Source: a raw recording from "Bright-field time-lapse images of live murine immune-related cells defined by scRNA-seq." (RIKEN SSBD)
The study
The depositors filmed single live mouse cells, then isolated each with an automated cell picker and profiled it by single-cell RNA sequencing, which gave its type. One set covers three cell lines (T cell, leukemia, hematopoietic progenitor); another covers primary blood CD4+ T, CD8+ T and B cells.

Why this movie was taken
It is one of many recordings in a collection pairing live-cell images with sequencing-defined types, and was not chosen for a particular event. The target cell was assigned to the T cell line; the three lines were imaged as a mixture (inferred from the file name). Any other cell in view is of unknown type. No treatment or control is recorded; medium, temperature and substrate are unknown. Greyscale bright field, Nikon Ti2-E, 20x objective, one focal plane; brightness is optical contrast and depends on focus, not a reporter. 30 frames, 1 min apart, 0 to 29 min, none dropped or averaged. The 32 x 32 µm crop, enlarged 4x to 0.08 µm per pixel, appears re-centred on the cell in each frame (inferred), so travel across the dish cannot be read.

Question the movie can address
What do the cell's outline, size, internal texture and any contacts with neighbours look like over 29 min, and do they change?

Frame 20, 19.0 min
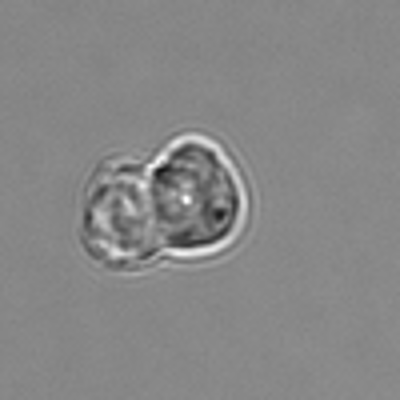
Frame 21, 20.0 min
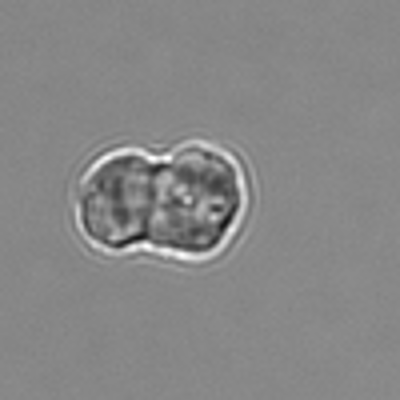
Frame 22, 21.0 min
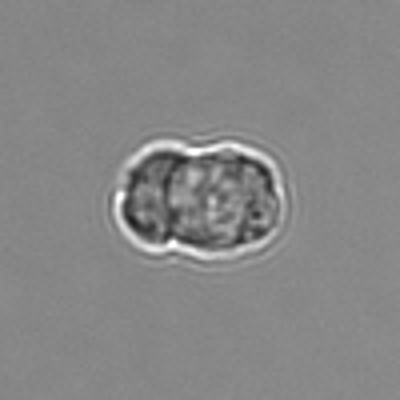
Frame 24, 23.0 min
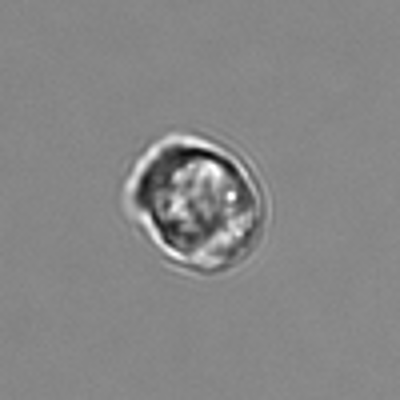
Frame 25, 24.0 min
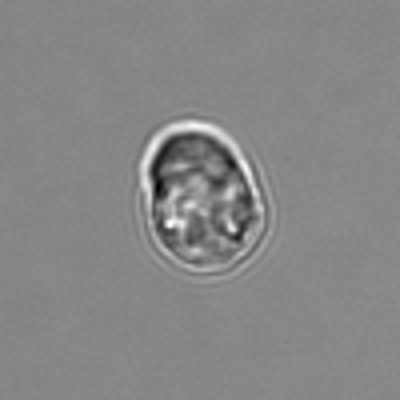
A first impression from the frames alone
The waist travels along the object at constant length, then the small lobe disappears. Seen: from 20 to 21 min the boundary moves about 2 µm toward the smaller end while length (about 13 µm) and area hold. It bows further into that end at 22 min, and the notches and boundary are gone by 25 min. Inference: a moving actomyosin constriction with contents flowing into the larger lobe fits without needing two cells. One cell sliding over another while spreading, or a tilt from 22 min onward, could look similar.

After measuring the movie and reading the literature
Two-lobed blood cell tumbles and rounds up
In one movie, a small two-lobed object among mouse blood cells loses its waist and ends as one oval body, but it turns as this happens, so neither a travelling constriction nor even a single cell is proven.

The tests that would decide the proposed mechanism cannot be run here. There is no myosin, actin, membrane or nuclear label and no z-stack, and no content could be followed across the waist. The case is one object in one of six movies; 0 of 5 others repeat it.

For the first 12 minutes a large lobe is joined through a broad neck to a smaller one. The object then turns so that the lobes overlap (frames 13-19), and returns side-on at frames 20-22.

One interval carries the travelling waist. From frame 21 to 22 the internal line moves about 1.8 µm to the left, in 4 of 4 bands, while length and area hold and both ends stay in focus. Against a ring travelling along the cell, the notches move only about 0.7-1.0 µm and the line ends up left of both. A rounded body bulging into, or lying over, its neighbour would do that. The line is also faint in 2 of 4 bands of frame 21.

The disappearance is seen through a turn: in frames 22-26 the long axis swings about 90 degrees, area dips to 78.7 µm² and one end loses its halo. The small lobe is not watched emptying. Projection in one focal plane, with 1-minute sampling and a re-centred crop, could therefore produce much of the apparent loss.

The end state differs from an overlapped view in focus and texture. All 5 final frames have both ends in focus and central contrast 18-22, against one defocused end and about 45 in frames 17-18. Yet a rigid tilted doublet could have the final area and length, shallow notches persist, and my automatic line detector failed its positive control, so absence of an internal line is a judgement by eye.

Size favours one cell. Across four mask settings the side-on object is 93-98% of the volume of the one leukemia cell and less than half that of each of three T-line cells; the final body is no smaller in 4 of 4 settings. This assumes rotational symmetry, rests on one leukemia reference, and sits oddly with the T-line label.

My best reading is one cell that rounds up while tumbling (about 60%); two attached bodies remain plausible (about 28%). Volume exchange is inferred; actomyosin is untested. The nearest opened paper, PMC2705188, shows RhoA-dependent contractions in drug-treated suspension B cells, so at best this is one untreated example of a known kind. The record does not mention it.

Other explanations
Two attached bodies (a cell plus a small cell or fragment), one sliding over the other: about 28%. For: the line bows past both notches; closed rings when stacked. If the right body is oblate in frame 21 (7.4 x 9.4 x 9.4 µm, about 342 µm³) and rounder in frame 22 (9.1 x 8.7 x 8.7, about 361 µm³), its volume need not change (my arithmetic), so flow is not required. A rigid two-sphere model tilted 40 degrees gives area 90 µm² and length 12.1 µm, like the end state. Against: 5 of 5 final frames are evenly in focus with low contrast, unlike frames 17-18; the total is the size of one cell.
Late cytokinesis with furrow regression, or fusion: about 9%. For: two lobes end as one. Against: unequal early lobes and a neck of about 6.4-8 µm that never narrows. Nuclei are not visible, so it is not excluded.
Tilt or projection alone, no shape change: about 3%. Tilt certainly contributes in frames 13-20 and 23-25; it does not easily give the 21-22 step or the final focus pattern.
Splice or exposure jump: not supported; background is 134-135 throughout.

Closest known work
Nearest opened: PMC2705188 (passages). Non-adhering cells, including chicken DT40 B cells grown in suspension, show RhoA-dependent cortical contractions after nocodazole, with myosin and active RhoA at the invaginations. Same: suspension lymphoid cells with contraction invaginations. Differs: drug-induced, labelled, cell number not in doubt. Left as new, if real: an untreated mouse cell with a wide, shallow waist that appears to move and then resolves.
PMC12148041 (passages): Drosophila fat body cells deformed by actomyosin waves, with belt-like squeezing and rounding. Differs: giant fly cells, labelled actin.
PMC3305346 (passages): curvature waves at about 35 µm/min in non-adherent Dictyostelium, absent without myosin II. Differs: far faster than about 1.8 µm in one minute here; amoeba.
PMC2808253 (passages): nocodazole makes CCRF-CEM T cells bleb through RhoA/ROCK. Differs: blebs, drug-induced.
PMC4275901 (not opened; search opening): myosin II cortical forces deform suspended fibroblasts.

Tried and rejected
Automatic dark-line score: failed its positive control. Frame 22, with a visible curved line, scores 1.06; control movies reach 1.9-3.5; end-state frames score 0.82-1.94. It neither supports nor refutes absence of a line.
Automatic notch-pair split: unstable for frames 5-8, 13 and 20-25; not used for 20-23, indicative only for 6-8.
Width-minimum split: unreliable for shallow notches.
Granule tracking: the dark granule near the right pole stays in the right part in frames 20-22; nothing could be followed across the line.
Area alone: cannot exclude a tilted doublet.
Volume in tilted or stacked frames falls to 395-530 µm³ (frames 13-19 and 23-25), so conservation is claimed only between side-on and final frames. One mask setting mis-segments some progenitor and T-line control frames (minima 42 and 653 µm³); medians are used.
All 10 searches were used; lymphocyte constriction-ring and furrow-regression searches gave nothing closer.

